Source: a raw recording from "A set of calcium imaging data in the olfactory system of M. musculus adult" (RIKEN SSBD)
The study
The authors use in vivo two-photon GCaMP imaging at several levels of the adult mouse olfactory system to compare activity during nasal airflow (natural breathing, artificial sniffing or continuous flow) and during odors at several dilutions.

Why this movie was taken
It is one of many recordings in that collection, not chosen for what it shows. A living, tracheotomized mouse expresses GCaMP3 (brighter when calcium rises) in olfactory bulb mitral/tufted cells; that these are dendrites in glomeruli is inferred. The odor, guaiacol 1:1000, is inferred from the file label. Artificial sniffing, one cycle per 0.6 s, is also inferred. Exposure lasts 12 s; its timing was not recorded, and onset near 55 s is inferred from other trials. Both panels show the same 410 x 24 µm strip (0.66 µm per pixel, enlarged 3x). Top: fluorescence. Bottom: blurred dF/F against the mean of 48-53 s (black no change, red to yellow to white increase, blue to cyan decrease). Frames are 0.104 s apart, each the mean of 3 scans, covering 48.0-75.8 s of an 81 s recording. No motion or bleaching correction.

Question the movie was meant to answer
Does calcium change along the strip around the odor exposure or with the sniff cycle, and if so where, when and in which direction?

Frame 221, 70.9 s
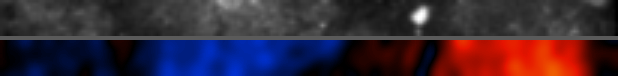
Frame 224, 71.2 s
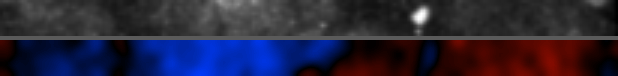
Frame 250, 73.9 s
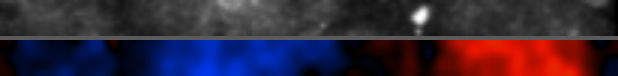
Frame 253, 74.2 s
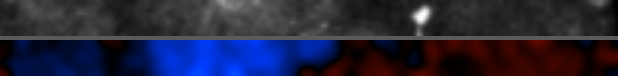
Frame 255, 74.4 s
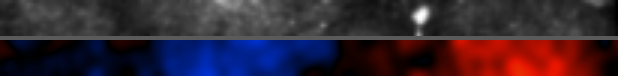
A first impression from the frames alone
Delayed post-odor depression with loss of airflow rhythm in the airflow-driven tuft. After presumed offset the tuft still peaks above baseline at 67.2 and 67.8 s. Its cycle average then slides to about -14% by 70.9 s and stays low, with the core swinging only about a third as much as before odor. A purely optical loss, such as a dilated vessel shading the tuft, should scale mean and rhythm by the same fraction. Here a mean loss near 15% accompanies a rhythm loss near two thirds, which favours reduced input or inhibition. Depression beginning about a second after offset is also awkward for receptor adaptation alone, which should already be present when odor ends.

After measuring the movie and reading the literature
Airflow-driven glomerulus is muted after the odor ends
In four of four repeats of one odor in one field of one mouse's olfactory bulb, a glomerulus that pulses with each puff of clean air became dimmer, and pulsed only about a third to a half as strongly, for several seconds after a 12-second odor ended; the cause was not tested.

The cause of this effect was not tested: there are no sensory-terminal recordings, blockers, blank trials, structural channel or airflow trace. What can be said concerns one glomerulus, one odor and four trials.

Before odor, the brightest glomerulus in the strip pulses with each artificial sniff while its neighbours barely do. Guaiacol excites all three. In 4 of 4 trials, after the presumed end of odor, this glomerulus settles 22-27% below its resting level (about 15-19% if detector offset is left in) and its sniff rhythm is 49-63% smaller. Its mean is half down 1.6-1.7 s after the left glomerulus. Before odor, single-cycle swings never leave 0.86-1.16 of their average; afterwards they reach 0.21-0.38.

This is unlikely to be optical. Every core pixel loses more rhythm than mean; equal loss would require more than twice the background seen in the adjacent gap. Registration is stable, the gap and right glomerulus are brighter rather than dimmer, and the core is bright again in the next trial. Averaging and blur apply equally before and after. Indicator nonlinearity may exaggerate the rhythm loss, and a small optical share of the mean loss remains possible. Sniff drive continues, since the right glomerulus gains a rhythm and the core's phase fits an unchanged pump.

The reader's step from 'delayed' to 'not adaptation' is weaker than it looked. Strictly before offset, rhythm is already 0.70-0.83 of baseline in 4 of 4 trials, while the mean sits just above baseline. Rhythm loss then leads mean loss, so lingering calcium or odor drive probably hides a suppression that began during odor. Against this, the swing returns to about its pre-odor size for one cycle at offset in 4 of 4 before collapsing. Simple adaptation does not predict that; a valve transient might.

Inhibition is the main rival. The right glomerulus regains its rhythm as the core loses its own, but cycle-by-cycle coupling is inconsistent (correlations from -0.60 to 0.00, 9-10 cycles each), and that glomerulus may simply see leftover odor. I put adaptation or reduced input at about 55% and inhibition at about 30%.

Habituation after long odors and suppressed mitral/tufted calcium are known, as is airflow-dependent basal activity. The nearest opened paper, PMC8059884, does not show clean-air rhythm and resting level falling together after odor in the passages read. The probable source paper could not be opened and may plot these traces. This is a clean, repeatable new case of a known kind.

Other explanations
1. Inhibition within the bulb, lateral or intraglomerular (about 30% as main cause). For: fall deepens after offset; the right glomerulus's rhythm returns as the core's falls. Against: cycle by cycle after offset, detrended core and right swings correlate at -0.60, -0.30, 0.00 and -0.07 (9-10 cycles each), so no consistent coupling; core and right means give -0.28, -0.13, -0.13 and -0.73. The right glomerulus is also far more active during odor, when the core is not below baseline.
2. Lingering low-dose guaiacol acting as an inhibitory ligand on the core's receptor (about 8%). For: right glomerulus stays +31-36%. Against: the same odor excites the core at the tested dose. Untested.
3. Altered airflow strength at valve switching (about 4%). For: one-cycle jump at offset in 4 of 4. Against: right glomerulus gains rhythm, pump phase preserved. No pressure trace.
4. Shading, focus drift, bleaching (about 3%). Against: unequal fractional loss, stable registration, gap +7 to +13% and bright cell 0 to +5%, recovery between trials. A small optical or axial share of the mean loss cannot be excluded.
5. GCaMP3 nonlinearity: may exaggerate rhythm loss at low calcium, so the mismatch of fractions is not a quantitative measure of input, but it still needs a real calcium fall (inference).

PROCESSING. Three-scan averaging attenuates the rhythm by a constant 5%; blur and gamma act equally before and after. The 48-53 s baseline defines zero but not the rhythm loss. The excerpt stops at 75.8 s, so full recovery is not seen within a trial.

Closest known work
Nearest: PMC8059884 (opened in part), glutamate and calcium in M/T dendrites under repeated inhalation. Same: M/T calcium suppression, often with glutamate below baseline, attributed to OSN adaptation, receptor-level inhibition or lost external-tufted drive. Differs: short odors; no clean-air rhythm after a 12 s odor in the passages read. What is left as new: the paired fall of clean-air rhythm and resting level, its 1.6-1.7 s lag, and the offset-cycle return.
PMC4585128 (opened in part): 30 s odor lowers later glomerular responses (70% at 1 min, recovered by 6 min); title attributes it to reduced peripheral input. Differs: probes odor responses.
PMC8474650 (opened in part): M/T adaptation arising in part within the bulb, 6 s intervals. Differs: odor-on responses.
PMC13116878 (opened in part): airflow-dependent basal glomerular activity; no post-odor time course in the passages read.
PMC3578271 (opened in part): odor-inhibited juxtaglomerular cells that rapidly resume firing at offset, unlike the delayed dip here.
PMC7335155, PMC3610170, PMC4672005 (opened in part): antagonism in sensory neurons; M/T habituation and sniff-driven offset responses; adaptation resembling lower concentration. No matching dip in the passages read.

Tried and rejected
Single scaling of one airflow component plus a static floor: does not fit the fall, because the mean/rhythm loss ratio changes steadily. Pump stop or phase reset: phase fits a constant 1.673 Hz, although the post window alone fits 1.658-1.669 Hz. In-plane motion, bleaching, global dimming: rejected. Cycle-by-cycle push-pull between core and right glomerulus: not supported consistently. My earlier fixed-time reading, that trial 15 lacked rhythm loss before offset (0.92 at 66.5 s), came from a window that straddled its earlier offset; aligned, it is 0.83. The reader's claim that late onset argues against adaptation: weakened by loss before offset in 4 of 4, though the offset-cycle return keeps it alive. Ten searches found no report of the same observation.

